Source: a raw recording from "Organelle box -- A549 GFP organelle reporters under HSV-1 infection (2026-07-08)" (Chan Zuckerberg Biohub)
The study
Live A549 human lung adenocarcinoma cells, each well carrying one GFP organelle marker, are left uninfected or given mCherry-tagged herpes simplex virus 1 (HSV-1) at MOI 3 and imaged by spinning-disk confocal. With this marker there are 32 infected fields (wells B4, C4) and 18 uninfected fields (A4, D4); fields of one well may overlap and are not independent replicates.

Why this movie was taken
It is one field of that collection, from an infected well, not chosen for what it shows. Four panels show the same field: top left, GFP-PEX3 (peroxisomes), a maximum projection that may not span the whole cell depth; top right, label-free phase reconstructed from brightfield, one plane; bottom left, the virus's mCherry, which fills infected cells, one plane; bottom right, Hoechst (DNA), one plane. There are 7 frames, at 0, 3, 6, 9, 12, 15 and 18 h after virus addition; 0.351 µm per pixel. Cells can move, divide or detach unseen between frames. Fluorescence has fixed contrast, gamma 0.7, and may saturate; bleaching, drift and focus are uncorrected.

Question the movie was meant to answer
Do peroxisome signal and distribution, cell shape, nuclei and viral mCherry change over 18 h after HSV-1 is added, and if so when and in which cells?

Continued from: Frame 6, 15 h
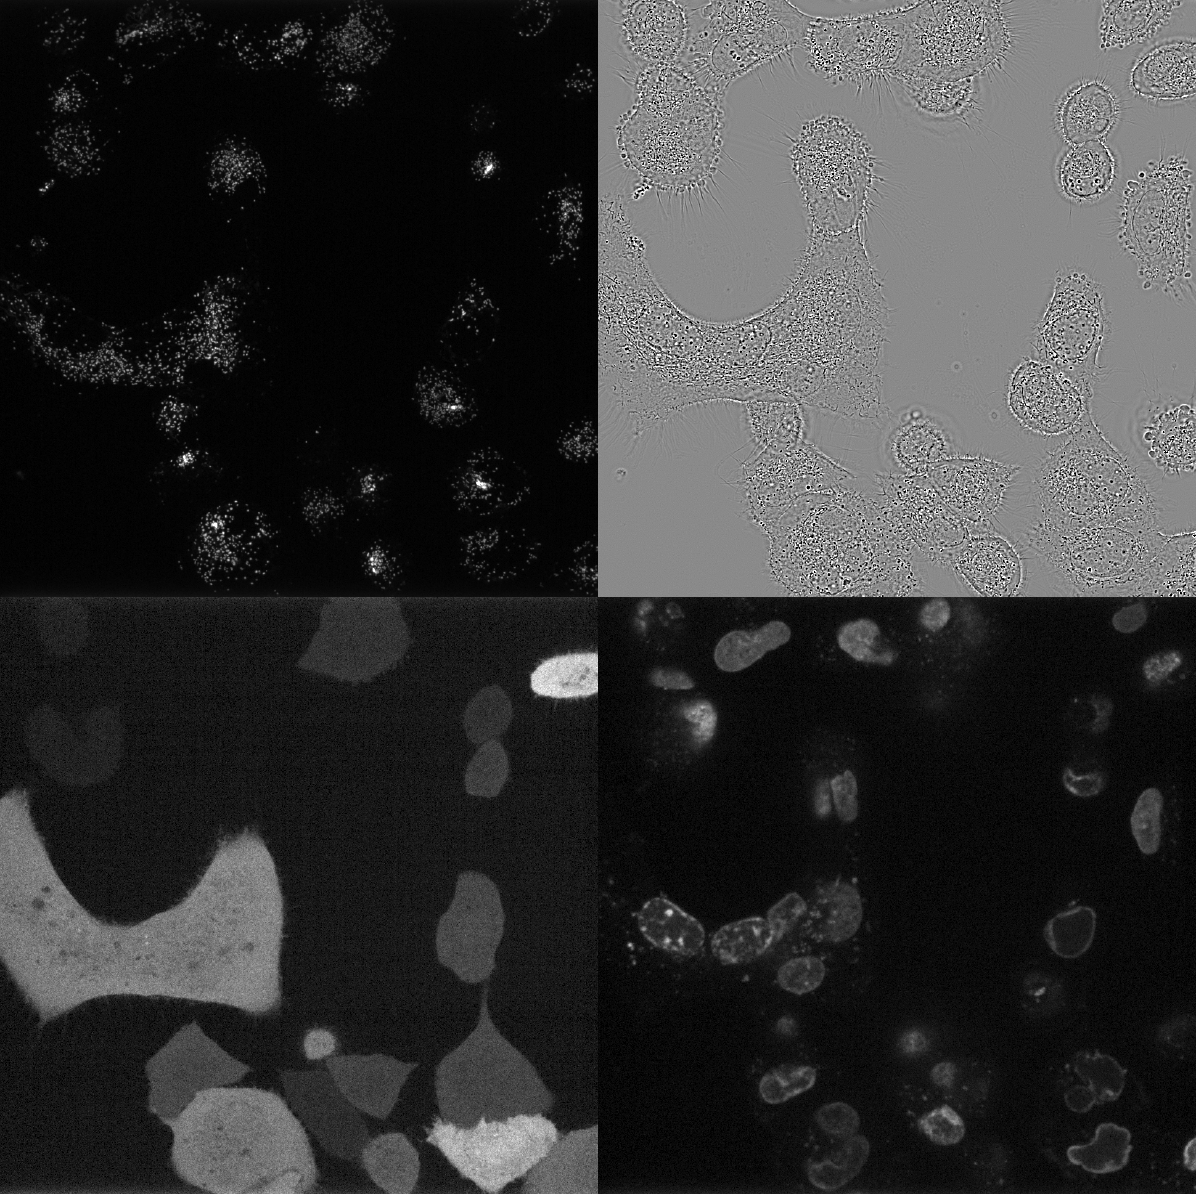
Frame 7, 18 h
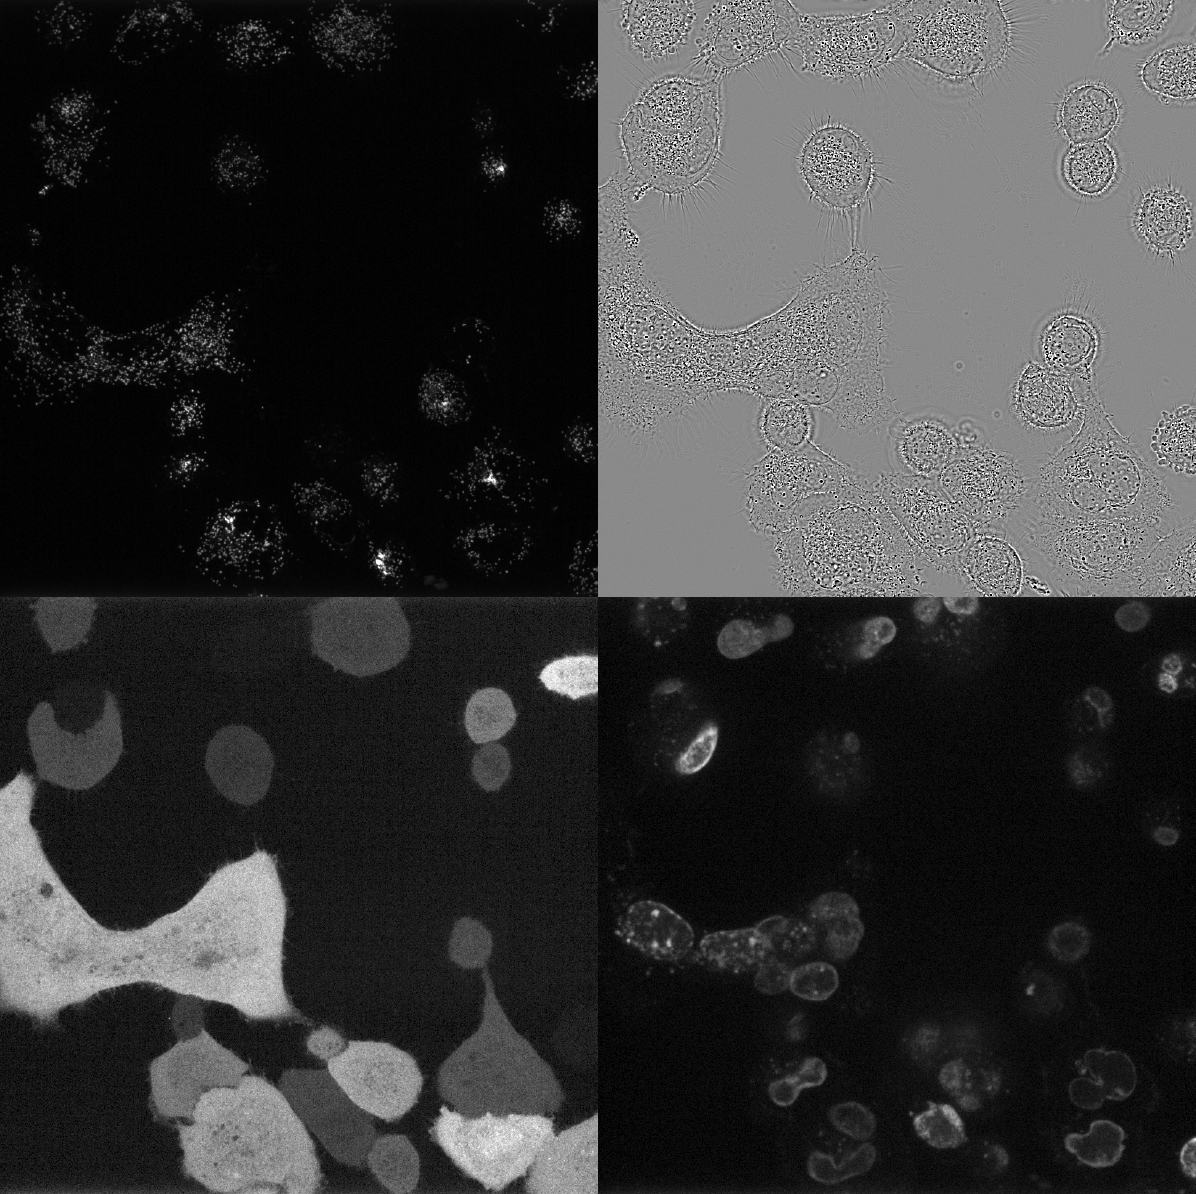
Infection is now advancing in parallel across the field, but cytoplasmic sharing stays selective. The fused mass brightens again as its nuclei crowd and overlap. The body that had pressed against it has rounded away, leaving a thin tether, and has its own modest mCherry; a small rounded cell touching the opposite edge is similarly modest. Both probably express virus independently, since fusion should equalise reporter. The brightest flat cell and its dimmer neighbour likewise still keep a sharp border.

Rounding continues out of step with expression. One positive cell has shrunk to a ball, a spread cell has rounded while negative, and the cell that had the peroxisome crescent remains negative.

Near the sheet edge, a positive cell cups a much dimmer neighbour that has just gained a trace of mCherry, and its own nucleus lies compressed to one side, suggesting engulfment or simple overlap. The most mCherry-rich cell still has its DNA in separate clumps, as at 12 h, perhaps dying.

Peroxisomes remain discrete, dispersing somewhat in the mass and through some rounded cells; in the positive cell that shrank to a ball few are left in view. Across the field their puncta have lost about half their brightness since 0 h, against a quarter to a third in two uninfected fields. Bleaching may account for part; dilution, reduced expression and rounding out of the projected depth could supply the rest.

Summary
HSV-1 delivers its DNA to the nucleus, where its genes are expressed and its genome replicates; accumulated mCherry reports infection later than entry. From 0 to 3 h, these A549 cells formed a motile, adherent sheet without detectable mCherry, and peroxisomes rearranged as cells moved. By 6 h some cells had contracted and rounded, still negative, while one flat cell showed a trace of mCherry. At 9 h mCherry was plain in three cells and faint in two rounded ones, while the sheet lost cohesion. By 12 h it was widespread, and a large mCherry-filled mass joined nuclei from formerly separate cells, probably by virus-driven fusion; chromatin rims and coarse clumps, consistent with viral replication compartments, appeared in it. By 15 h the mass had brightened about fourfold, nearly evenly. By 18 h most cells were positive at very different levels, many were rounded, and one of the brightest had had its DNA in separate condensed bodies since 12 h. Peroxisomes stayed punctate throughout, clumping in some contracting cells and spreading along the fused mass, while their signal fell.

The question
Largely yes. mCherry is absent at 0–3 h, a trace in one cell at 6 h, present in a minority at 9 h and widespread by 12–18 h. Shape changes are clear from 6 h; uninfected fields stay flat and fill their gaps, while two other infected fields also retract, so infection of the culture is the likely cause even though some cells round before or without detectable mCherry. Chromatin margination is convincing in flat positive cells, beginning at 6–9 h in the earliest one and clear in several at 12–18 h. Overall Hoechst dimming occurs partly in uninfected fields too, and dim nuclei in rounded cells may be out of focus. Peroxisome distribution follows cell shape, including in negative cells. Summed GFP-PEX3 falls to about 36% of its 0 h level (about 43% in two other infected fields) but to only 87–100% in two uninfected fields, so bleaching alone does not explain it. Loss of cells from view, dilution, reduced expression or rounding out of the projected depth remain possible. Other work reports more peroxisomes in HSV-1 infection (PMC9366835); no such rise is seen here.

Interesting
1. Fusion appears selective: the mass has even mCherry by 12 h, while touching cells remain negative or dimmer at 15–18 h, and one bright cell keeps a sharp border with a dim neighbour from 12 to 18 h. Nuclei in the mass differ in chromatin state; the two most altered at 12 h are apparently a pair that lay together from 0 h. Viral glycoproteins or partner surface state might limit fusion, and nuclei might start infection separately. Fusion is likely; the reasons are guesses. Test with mixed cytoplasmic dyes, frequent imaging, gB inhibition and replication-compartment (ICP8) staining.

2. Rounding and reporter level are uncoupled: some cells rounded at 6–9 h before becoming clearly positive, and the peroxisome-crescent cell was still negative at 18 h, with a condensed DNA speck from 15 h. This could mean early viral gene activity, restricted infection, stress or death. The observation is firm and uninfected fields lack such group rounding, but the cause is open. Test with ICP0/ICP4 staining and UV-inactivated virus.

3. At 15–18 h a positive cell cups a neighbour that is negative at 15 h and only faintly positive at 18 h, and its own nucleus lies flattened at the side. This resembles entosis, perhaps favoured by detachment, but overlap is equally possible. Confidence is low. Test with z-stacks, membrane labelling and ROCK inhibition.

